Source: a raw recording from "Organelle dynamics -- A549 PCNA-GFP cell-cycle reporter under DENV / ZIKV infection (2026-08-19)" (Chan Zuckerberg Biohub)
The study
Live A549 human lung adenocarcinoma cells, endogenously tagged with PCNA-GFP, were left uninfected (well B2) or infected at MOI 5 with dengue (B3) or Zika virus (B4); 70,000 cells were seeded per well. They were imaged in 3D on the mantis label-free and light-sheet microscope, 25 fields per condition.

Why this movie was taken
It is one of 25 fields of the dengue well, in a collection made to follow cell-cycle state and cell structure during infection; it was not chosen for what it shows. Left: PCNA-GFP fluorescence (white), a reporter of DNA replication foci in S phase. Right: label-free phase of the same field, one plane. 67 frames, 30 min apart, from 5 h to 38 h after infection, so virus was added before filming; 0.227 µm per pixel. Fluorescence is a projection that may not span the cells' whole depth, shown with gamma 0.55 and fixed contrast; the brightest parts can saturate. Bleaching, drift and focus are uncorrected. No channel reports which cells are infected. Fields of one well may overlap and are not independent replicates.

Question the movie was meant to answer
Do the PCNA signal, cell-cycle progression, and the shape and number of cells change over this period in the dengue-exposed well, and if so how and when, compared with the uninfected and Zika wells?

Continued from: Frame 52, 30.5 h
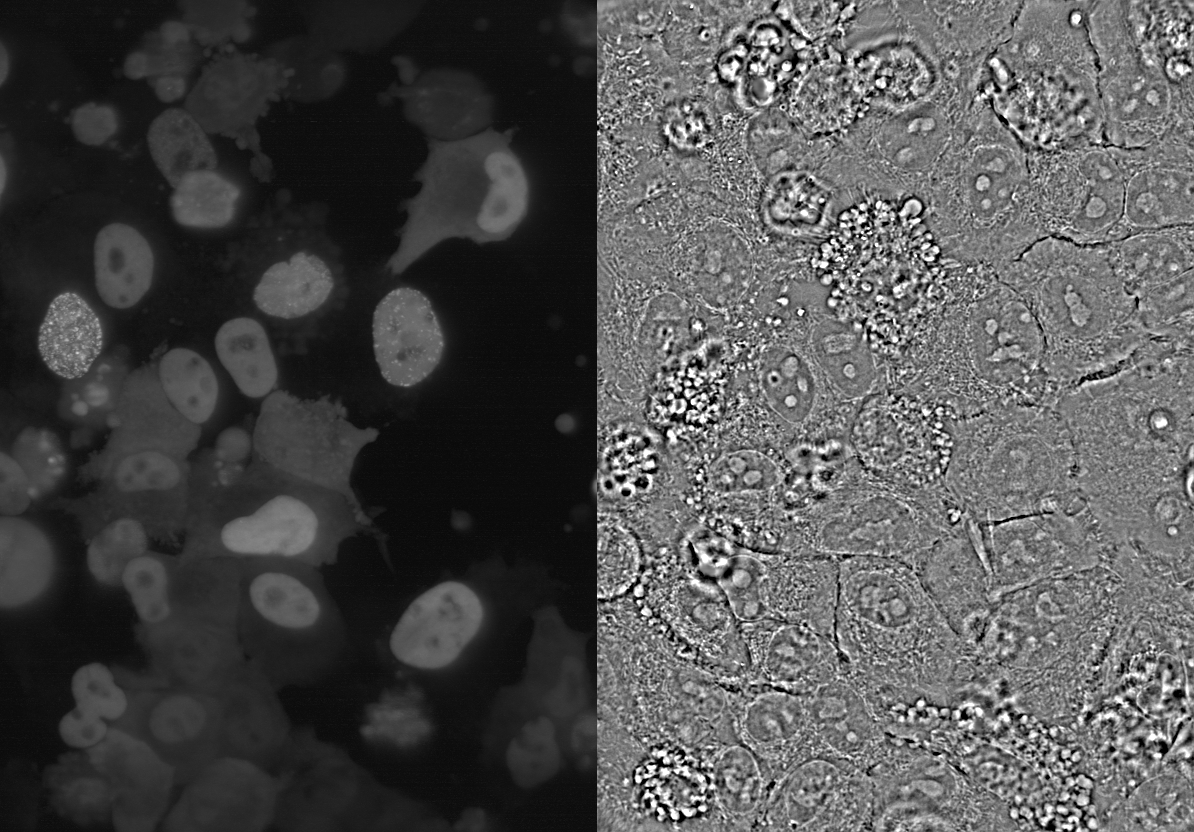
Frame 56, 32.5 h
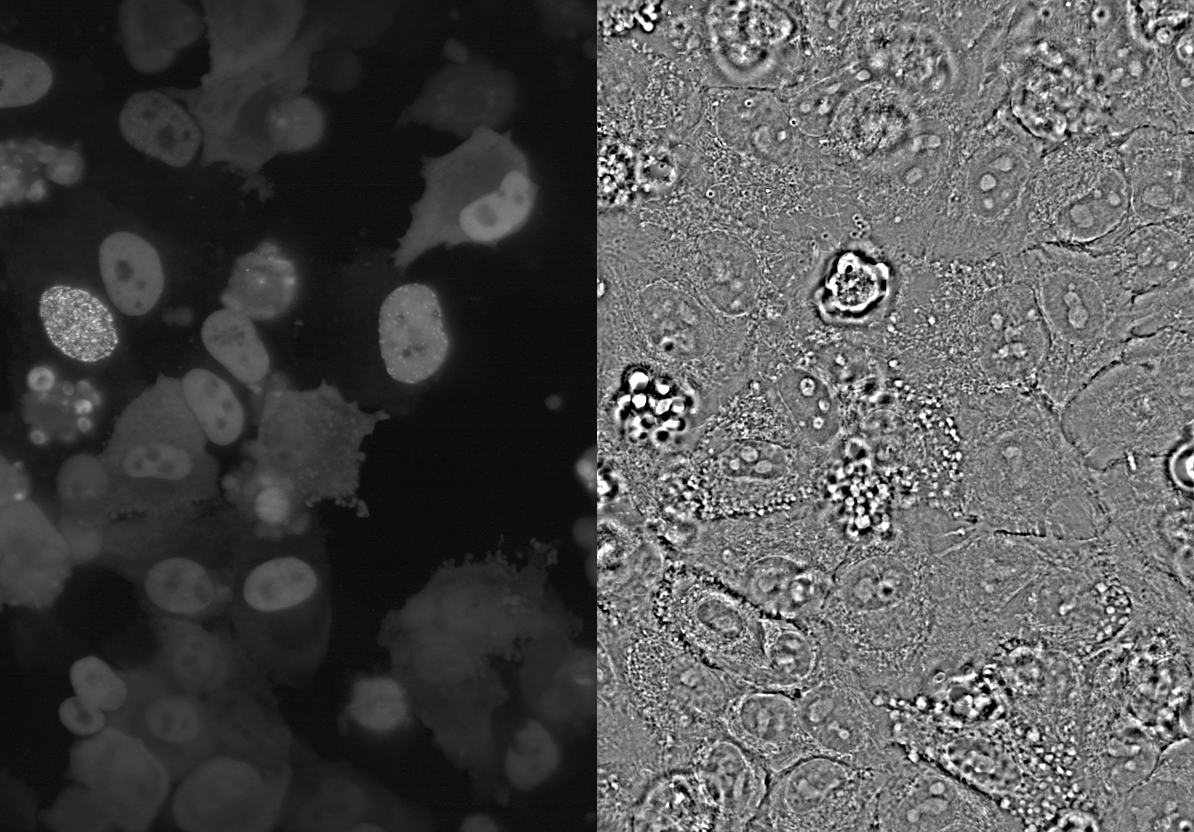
A long G2 ends in death for one cell and in division for another, so the sheet is losing and producing cells at once. The kidney-shaped nucleus stays smooth through 31.5 h, then condenses into a small PCNA-bright mass by 32.0 h and is a rounded remnant among blebs at 32.5 h. It died 6–7 h after losing its foci without visibly entering mitosis.

The large lower-right nucleus waited just as long. It lost its foci by 24.5 h, yet PCNA spreads through its rounded cell at 31.0 h, two daughters are present by 31.5 h, and they flatten with ruffled edges by 32.0 h. A G2 of 6.5 h is therefore compatible with division here, and the first cell's wait does not by itself explain its death; unresolved replication damage or viral stress are both possible. The left-edge mitotic cell also re-spreads, but I cannot resolve its daughters.

The crumpled oval nucleus fragments by 31.0 h and its cell contracts into a compact body, supporting apoptosis. The left and isolated right-hand nuclei keep their foci, and no new S-phase entry is clear. The slow central daughter still has cell-wide PCNA about 10 h after division. Infection remains unmarked.

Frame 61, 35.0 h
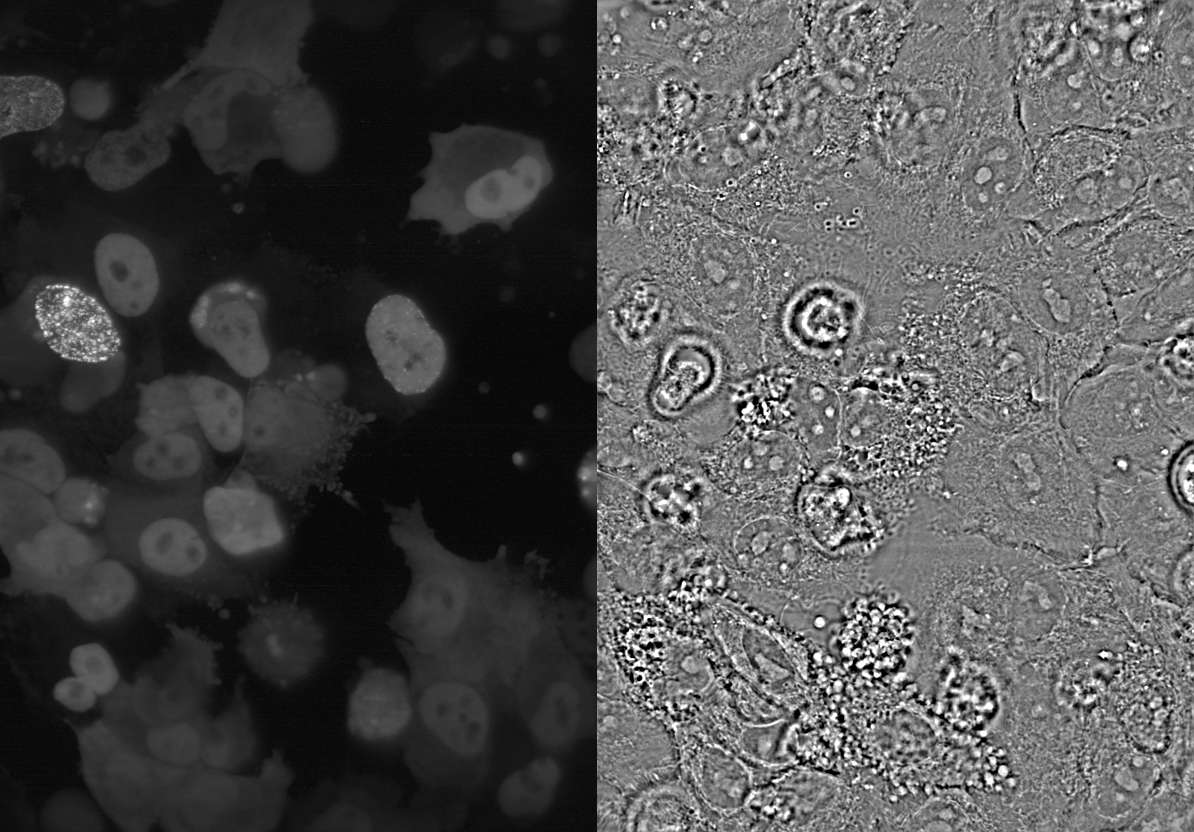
Death and contraction are opening the sheet, yet one cell has begun replicating again. The lower-central cell keeps a smooth, intact nucleus through 34.0 h; by 34.5 h it has rounded up with a shrunken nucleus, and by 35.0 h only a PCNA haze with a small core remains inside a blebbing ball. Its collapse, probably apoptotic, leaves a nearly featureless gap. To its upper left, a spread cell with cell-wide PCNA contracts into blebs from 34.0 h, though an intact nucleus persists beside it. The kidney-shaped nucleus's remnant compacts into a refractile body, its PCNA spreading throughout.

The upper left-edge nucleus turns from diffuse to punctate by 34.5 h, the first clear S-phase entry I have noted since 20.5 h. The left S-phase nucleus, replicating since 20.0 h, gathers PCNA into coarser foci, while the isolated right-hand one retains only sparse peripheral spots, suggesting later S or a few lingering sites. In the lower-right cells that divided by 31.5 h, one nucleus is clearly PCNA-enriched by 34.0 h, so post-mitotic recovery still works there. Infection remains unmarked.

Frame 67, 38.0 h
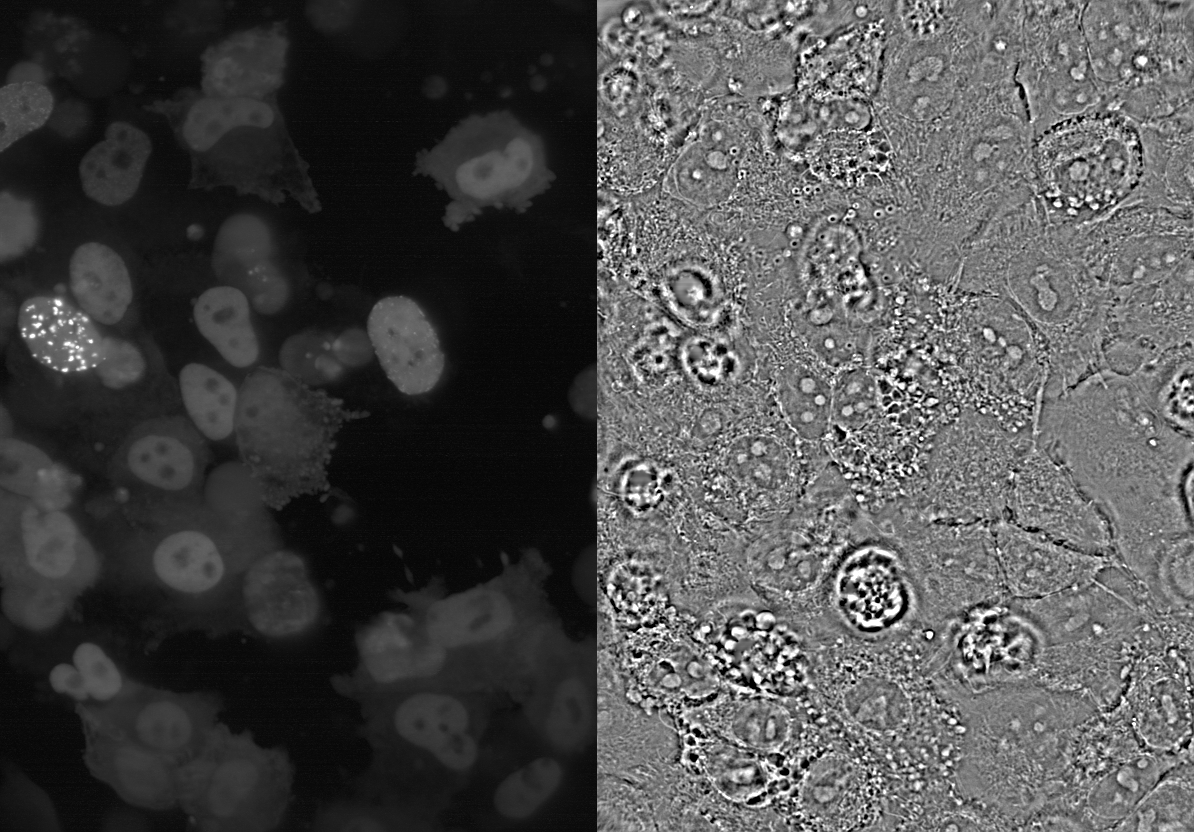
Replication and death still run side by side at the end of the recording, and I see no clear new division. The left S-phase nucleus shows the clearest progression: its many PCNA foci consolidate steadily into fewer, larger, brighter clusters, as expected when late-replicating heterochromatin is copied, and 18 h after it began it has still not finished. The isolated right-hand nucleus has kept a few rim spots for about 13 h without rounding up, so it may be held in G2 with lingering PCNA sites, perhaps of repair.

The kidney-shaped cell's dead remnant, compact and filled with PCNA at 35.0 h, swells into smooth, dim balloons by 36.0–36.5 h and loses most of its signal, while its refractile contrast in phase fades. This fits late rupture of an apoptotic body rather than division. Above it, the contracting PCNA-filled cell breaks into fragments by 35.5 h that gather into a compact cluster by 37.5 h, supporting apoptosis. The lower collapsed cell condenses into a refractile ball, and two top cells contract with bubbly surfaces by 38.0 h, possibly starting to die.

The slow central daughter still has cell-wide PCNA about 15 h after division. S-phase nuclei are now scarce, but this field alone cannot attribute that to dengue.

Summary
PCNA clamps gather at replication forks in S phase, disperse when copying ends, and spread through the cell when the nuclear envelope opens at mitosis. In this A549 sheet that cycle first ran asynchronously, with about 10–15 punctate nuclei until 17 h and repeated mitoses. S phases seen from start to finish mostly lasted 11–14 h, and one about 16 h. G2 usually lasted 1.5–4 h, but about 6 h in two cells that still divided. The first two cells to die, at 16.0 and 16.5 h, were daughters of earlier divisions with misshapen nuclei. Several cells completed S phase between 16.5 and 20.5 h, and a cluster of mitoses followed at 21–23.5 h. Deaths then recurred from 21 h onward. I noted no clear S-phase entry between 20.5 and 34.5 h, although cells already replicating progressed and divisions continued to 31.5 h. By 38 h only two or three nuclei showed foci, and many cells were blebbing, contracted or rounded.

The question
Partly. Within this field all three change. Punctate nuclei fall from about 12–15 before 17 h to about 9 at 20–22.5 h, 4 at 26–28.5 h and 2–5 later. PCNA-bearing nuclei and fragments fall from about 40 to 30, an approximate count because cells move, detach and overlap. Blebbing and rounded material grows from about 1% of the field at 5–8 h to 8% at 35–38 h. Bleaching does not explain the loss of foci: a nucleus that stayed diffuse throughout dimmed by only about a quarter, and the left S-phase nucleus is bright at 38 h.

Cell shape and death separate the wells best. A second dengue field also rises, from below 1% to about 5% blebbing, and a Zika field from about 1% to 5–6% mainly after 29 h, while three uninfected fields stay at or below about 0.6%. That fits virus-induced death, but the uninfected fields hold fewer cells, so crowding is not excluded. The loss of S-phase nuclei does not separate them: one uninfected field falls from about 14 at 20–22 h to 2–3 after 32 h, another stays between 4 and 10, and the third is too sparse to judge. Zika falls from about 21 to 2–4. S phase is also long without virus, 14.5–19 h in one control, so its length cannot be blamed on dengue. With one to three fields per well and no infection marker, this is a comparison of examples, not a test.

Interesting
1. Abnormal divisions often preceded death. The first two deaths were daughters with misshapen nuclei, about 4.5 and 10 h after division, and one cell of a pair that stayed joined until about 16 h died at 27.5 h. Yet the lobed sister of one victim persisted to 38 h without visible S-phase foci. Some daughters kept PCNA cell-wide for about 15 h, while others re-imported it within 1–2 h. In A549 cells infected with dengue virus type 2 at the same dose, proteins needed for cytokinesis and mitosis, including anillin and PLK1, are reduced at 28 h (PMC3966871), but the early errors here may predate that, and control fields also contain multinucleate cells. Chromatin and lamin labels with lineage tracking in all wells would test it.

2. The pinched nucleus lost most foci by 22 h, refilled by 23.5 h, smoothed at 25.5 h, then died around 32 h without mitosis. A neighbour with an equally long G2 divided at 31 h, so a fatal G2 delay is only weakly supported. EdU pulses, γH2AX and a CDK-activity reporter would test it.

3. S-phase entry became scarce from about 20.5 h while G2 cells still divided, hinting at a G1 block. The dengue study above found less CDK4 and CDK2, which would fit, but one uninfected field shows a similar decline, so density or partial synchrony could explain it. Blinded entry counts in density-matched fields, p21 staining, and dengue NS3 or E staining would separate these.

